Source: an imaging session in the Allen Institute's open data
# Flashed images hush layer 1 of visual cortex while driving the cells beneath it

The neurons at the very top of this mouse's visual cortex were more active in front of a blank screen than during an hour of looking at pictures for reward. About a third of them quietened when the task began and came back when it ended. One of the eight pictures, the one that evoked the smallest response in deeper cells, partly lifted this hush. Beneath layer 1, the cortex reported picture changes whether or not the mouse licked for them. The mouse's feet often reported them too: it braked for many of the changes that it was scored as missing.

## The circuit and the experiment

Layer 1 of the primary visual cortex holds few cell bodies, nearly all of them inhibitory. They sit among the dendritic tufts of pyramidal cells, where feedback from other brain regions arrives. Layer 2/3, below, is mostly excitatory and receives visual input from layer 4. Two kinds of interneuron help set its responsiveness. Somatostatin (SST) cells pool local excitation and send inhibition up to layer 1, and vasoactive intestinal peptide (VIP) cells inhibit the SST cells.

In this Allen Institute session, an adult male mouse expressed the calcium indicator jGCaMP8s in neurons of all classes, concentrated in their cell bodies. Eight planes, each 400 µm wide, were imaged 9.5 times a second and yielded 1,529 neurons. The plane at 42 µm, with 51 scattered cells, is taken here as layer 1. The plane at 84 µm lies near the top of layer 2. The 1,340 cells at 128–316 µm are called the deeper cells. No cell's molecular type is known.

The mouse was at the last stage of training in change detection. One of eight familiar natural images flashed for 250 ms every 750 ms, and a lick just after the image changed earned water. Five minutes of grey screen came before and after the hour-long task. A 30-second film, shown ten times, ended the session.

The mouse caught 70 of 168 changes and cut short 78% of trials by licking too early. From about minute 36 to minute 48 it kept running but licked a fifth as often, and caught 6 of 69 changes. Outside this lull it caught 64 of 99.

Activity is given as percent change in fluorescence (ΔF/F) from a sliding baseline, after removal of leaked screen light. A flash response is the rise over the preceding grey gap. The basic visual code was strong: 60% of cells responded to at least one image, and during running the population identified the image on about 99% of held-out flashes.

## Layer 1

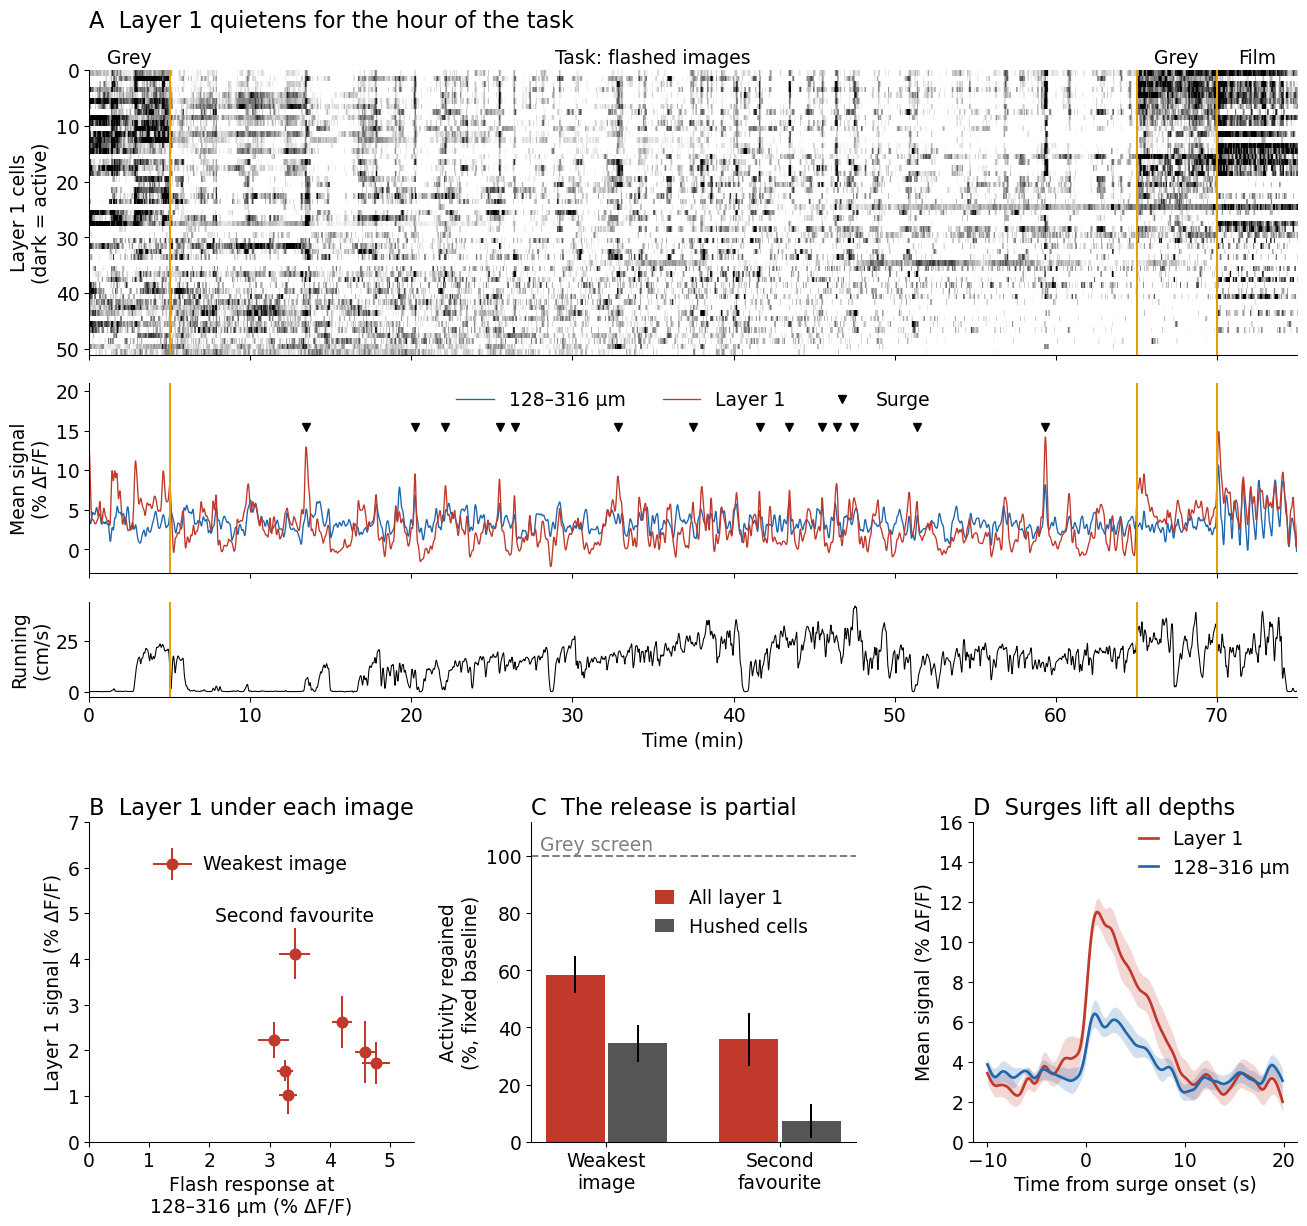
### 1. Layer 1 is turned down for the whole task

At matched running speeds, layer 1 cells averaged 5.3% on the grey screen and 2.3% during the task. The deeper cells showed no such drop. Of the 51 layer 1 cells, 23 fell by more than a standard deviation when the task began, 22 rose by as much when it ended, and 16 did both (panel A). These hushed cells are 31% of the layer, against 3% of deeper cells. At arbitrary moments in mid-task, no more than three layer 1 cells showed such a rise. The counts use a fixed baseline, which preserves slow shifts in brightness, and are less certain than the average effect.

Fading of the indicator cannot explain a fall that reverses an hour later, and the effect survived full subtraction of the glow from surrounding tissue. Working for water explains little of it, because layer 1 stayed low, at 2.8%, through the lull. Nor does every visual stimulus suppress the layer: it averaged 6.3% during the film, although some cells stayed low. The flashes probably hold it down. No new images were flashed, so whether familiarity matters is unknown.

Other work offers a mechanism. In auditory cortex, layer 1 interneurons marked by the gene Ndnf are strongly inhibited by SST cells. They respond less to louder sounds, and this reverses when SST output is blocked (Abs et al., 2018, Neuron). The flashes may recruit the same inhibition here, although this session did not identify SST cells.

### 2. The weakest image partly lifts the hush

Seven images evoked responses of 3.1–4.8% in the deeper cells and held layer 1 at 1.0–4.1%. The eighth evoked only 1.4%, and while it was repeating layer 1 stood at 6.1% (panel B). The difference appeared in both halves of the task and persisted through the gaps between flashes. This looks like full recovery, but a sliding baseline understates the long grey-screen plateaus. Against a fixed baseline, the layer regained about 60% of its lost activity, and the hushed cells about a third (panel C).

Layer 1 cells largely shared two favourite pictures. Of the 27 whose mean activity distinguished between images, 13 preferred the weakest and 9 preferred one other, which evoked an ordinary response below. Deeper cells spread their preferences evenly, with 10–15% going to each image.

Part of layer 1's image tuning may thus be escape from an inhibition that deeper flash responses drive. The evidence is a single image, however. Deeper cells stayed active in its gaps, so their average activity was ordinary, at 3.4% against 2.4–4.3% for the rest. Among the other seven images, a stronger deep response did not predict a quieter layer 1 (r ≈ −0.1).

### 3. The hush breaks in surges that involve every depth

From time to time the hushed cells came on together. The 14 largest surges lasted a median of 7 seconds, and the layer's mean signal climbed from about 3% to 11% (panel D). They raised 65% of layer 1 cells and 17–30% of the cells in each other plane, and lowered about 2% of cells at most.

Many surges coincided with events on the screen. Eight began within three seconds of a missed change, against three expected by chance, and none that close to a caught one. Six began during the weakest image, which filled only a tenth of the task. Running speed was ordinary, 17 cm/s against 16 expected. Bouts of licking became rarer, at 0.12 per second against 0.20. The background glow in layer 1 did not change, which argues against an optical disturbance.

Layer 1 and the deeper cells are thus not simply on a seesaw. Both rose more than the images and running could explain. A burst of arousal, carried by acetylcholine or by long-range input to layer 1, is a plausible guess. Pupil size was not available to test it, and an eye movement could also contribute.

## What a change does

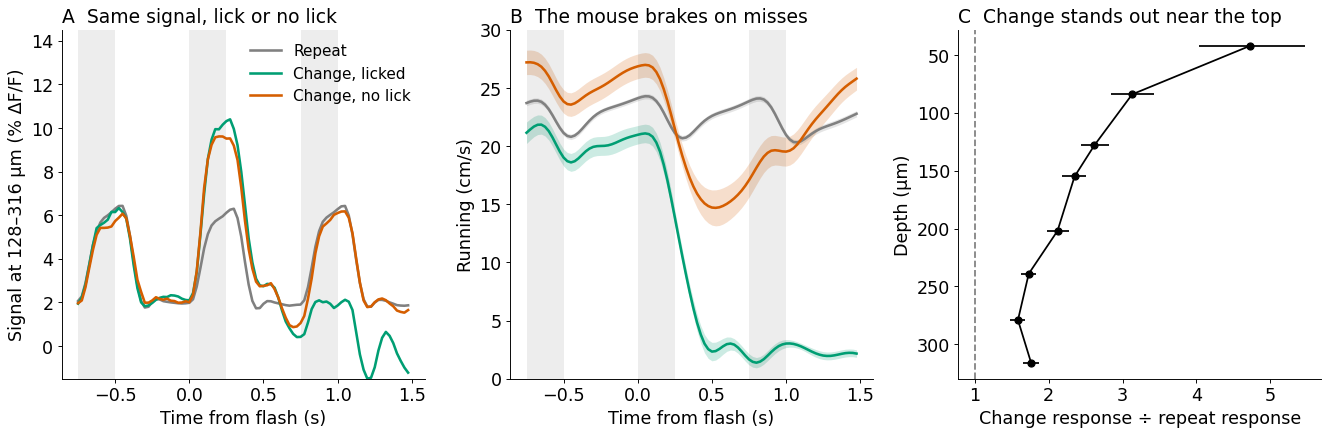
### 4. Superficial cells favour change, while deeper cells keep reporting repeats

During running, a changed image evoked 6.9% in the deeper cells, twice the 3.4% evoked by the same images as repeats. Between a quarter and a half of all cells responded significantly more to a change, depending on how strictly background glow was removed. At most 2% responded less. The advantage lasted a single flash. After missed changes, where drinking did not intervene, the second showing already evoked only 3.6%.

The advantage depended on depth (panel C). A change evoked 4.7 times the repeat response in layer 1, 3.1 times at 84 µm, 2.5 times at 128–155 µm and 1.7 times at 239–316 µm. Full background subtraction preserved this gradient, and among clearly driven cells it ran more gently, from 2.6 to 1.5. It arose mainly because responses to repeats grew with depth, from a brief 0.8% in layer 1 to 2.6% at 128 µm and 5.3% at 279 µm. So the layer that is hushed during the task still answers when the picture changes.

Visual responsiveness is known to increase from layer 2 towards layer 4 (O'Herron et al., 2020, eNeuro). Models with depressing synapses reproduce both neural responses and mouse errors in this task (Hu et al., 2021, PLoS Computational Biology). If each relay upward from layer 4 adds some depression, repeats would be progressively filtered out, as seen here. That is an interpretation, and dimmer imaging at depth may also favour the detection of strongly driven cells there.

### 5. Missed changes reach the cortex, and often the feet

The deeper cells responded almost equally to changes that the mouse caught and those it missed, at 6.9% and 6.6% (panel A). Allowing for image and running speed left no reliable difference. A readout of the whole population, tested on held-out trials and set to flag only 5% of repeats, detected 77% of caught changes and 77% of missed ones.

The mouse often acted on changes without licking (panel B). On 74 misses during running, with no lick within 1.5 seconds, it slowed from 25 to 16 cm/s. Over the same interval, repeats left speed unchanged at 23 cm/s. On 41% of these misses it braked harder than on 95% of repeats. The slowing was distinct by 0.29 s, earlier than the typical successful lick at 0.42 s. It appeared both in the lull, which held two thirds of the misses, and outside it.

For a given image, a stronger cortical change signal went with harder braking (rank correlation 0.34, p = 0.003). Braking itself does not seem to create that signal, since spontaneous braking on repeats came with smaller responses. Nor did the signal guarantee braking: it was present on 75% of the misses without a clear brake.

Many misses in this trained animal were therefore not failures to see. The block probably lay downstream of this cortex, in the decision to lick. The brake could be the first step of a learned stop-and-lick sequence, or an orienting reaction to anything new.

## Running and the gaps between flashes

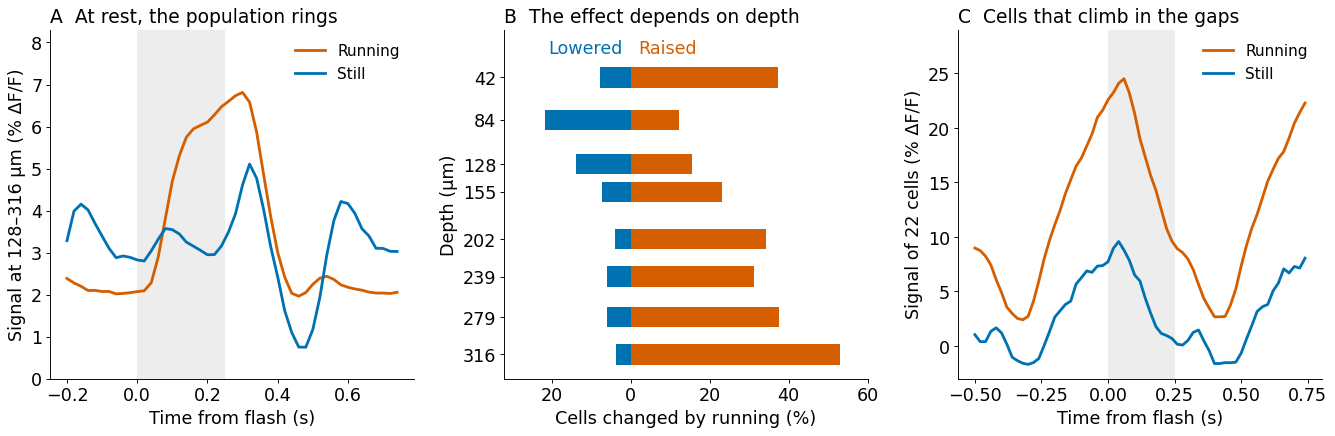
### 6. Running turns a ringing response into a sustained one

In the running mouse, the deeper population rose during each repeated image and fell back in the gap. In the still mouse it barely rose during the image. It peaked at 0.32 s, just after the image vanished, dipped at 0.47 s and rebounded at 0.59 s, resembling one cycle of a rhythm near 4 Hz (panel A).

For the same images, running raised activity around the flash from 3.6% to 5.8%. Gap activity looks lower during running, but that difference vanished when background glow was fully removed or nearby moments were compared. Most of the gain in flash response was reached by 10–15 cm/s. The still cortex was not blind, though. Some cells kept strong responses, and the 14 changes that arrived at rest evoked 5.4%.

Individual cells differed with depth (panel B), although brain movement could contribute. Overall, running raised activity during flashes in 29% of cells and lowered it in 9%. At 316 µm, 53% were raised and 4% lowered. At 84 µm the balance reversed, with 12% raised and 22% lowered. Layer 1 broke the trend, with 37% raised and 8% lowered. On the grey screen, running brought no general increase below layer 1, so its main effect there was on visual drive.

Most stillness came early in the session, which makes time a rival explanation. Yet running gave the larger response in 9 of 11 sequences of a single image that contained both states. The rebound was much weaker in later pauses, so it may require settled rest.

Running is known to increase visual responses in this area (Pakan et al., 2016, eLife), and familiar stimuli can evoke oscillations near 5 Hz (Gao et al., 2021, Journal of Neuroscience). The ringing here may be a related cycle of inhibition and rebound, which the running state damps.

### 7. A few cells climb through each gap

Twenty-two cells, 1.4% of the population, ramped up strongly before the flash for at least five of the eight images (panel C), and about as many again did so weakly. During running the 22 rose from about 2.5%, 0.2 s after an image vanished, to 24% just after the next appeared. The image then shut them down. Fourteen lay at 155 µm or above, but only three belonged to the 16 hushed layer 1 cells.

They behaved as a group. Running raised 21 of the 22, and their flash-to-flash fluctuations were ten times as correlated as those of ordinary pairs (0.10 against 0.01). They fell silent for about a second when the mouse stopped to drink. VIP cells ramp in this way between familiar images (Garrett et al., 2020, eLife), so many of these may be VIP cells.

The ramp looks like anticipation, but two observations favour a simpler account. It was as large in the lull as when the mouse was working. And about three quarters of the climb merely returned the cells to their average level on a steady grey screen. Much of it could be recovery from inhibition delivered by the previous flash. No flashes were omitted in this session, so a true timing signal remains untested.

Another 96 cells ramped for only one or two images, and about half of them lay in the two deepest planes. Ramping alone is therefore a poor badge of cell type.

## Neighbours and the blank screen

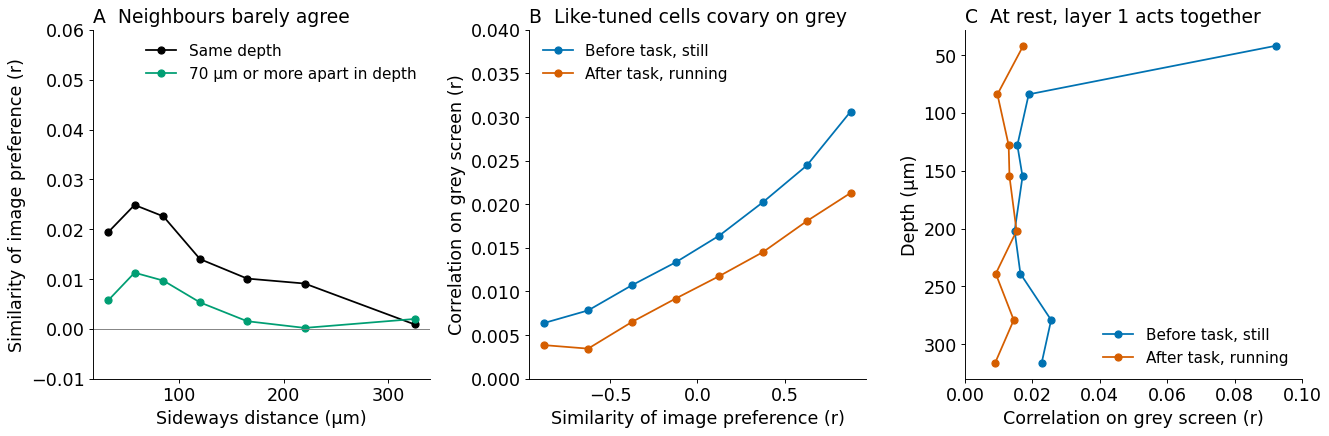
### 8. Neighbours barely share preferences, but like-tuned cells share activity

Neighbouring deeper cells had almost unrelated image preferences (panel A). A reliably tuned cell's preferences correlated at 0.88 with its own on other trials. They correlated at only 0.02 with those of cells 20–60 µm away in the same plane, and at 0.005 beyond 200 µm. Cells stacked above one another at well-separated depths agreed no better, so there was no sign of columns. Touching cells were far more alike, but they probably share light.

With no image on the screen, cells with similar preferences still fluctuated together (panel B). Before the task, with background glow fully removed, closely matched pairs correlated at 0.030 and unrelated pairs at 0.015. After the task, during running, the values were 0.021 and 0.010. The link was thus present before the day's first image, as expected if like-tuned cells have lasting connections or common inputs. Distance mattered about as much: before the task, pairs 20–60 µm apart correlated at 0.028, and pairs beyond 200 µm at 0.014.

The link with preference was a small part of spontaneous activity. The population patterns that distinguish the eight images accounted for 1.6% of its variance, about three times chance. An equal number of the leading spontaneous patterns accounted for 8–10%.

Layer 1 again stood apart (panel C). In the still mouse before the task, its cells correlated at 0.09, against 0.015–0.026 in every other plane. The layer's signal doubled around spontaneous licks, and excluding licks and fidgets lowered the correlation to 0.06. During running, before or after the task, it fell to 0.02. A shared signal of arousal that fluctuates at rest would explain the coherence, as might electrical coupling among the cells.

## What this adds up to

In this one mouse, the top third of a millimetre of visual cortex treated a familiar stream of images in different ways at different depths. The deepest cells kept reporting each picture, especially during running. Superficial cells responded mainly to changes. A large group in layer 1 was held down for an hour. A blank screen or a brief surge released it, a film released most of it, and a weak picture loosened the hold.

If those layer 1 cells inhibit pyramidal tufts, as their counterparts elsewhere do, the flashes may shift control of the tufts from layer 1 to locally driven SST cells, as Abs and colleagues proposed for loud sounds. Here that remains a guess. It predicts that blocking SST output would lift the hush and erase layer 1's preference for the weakest image.

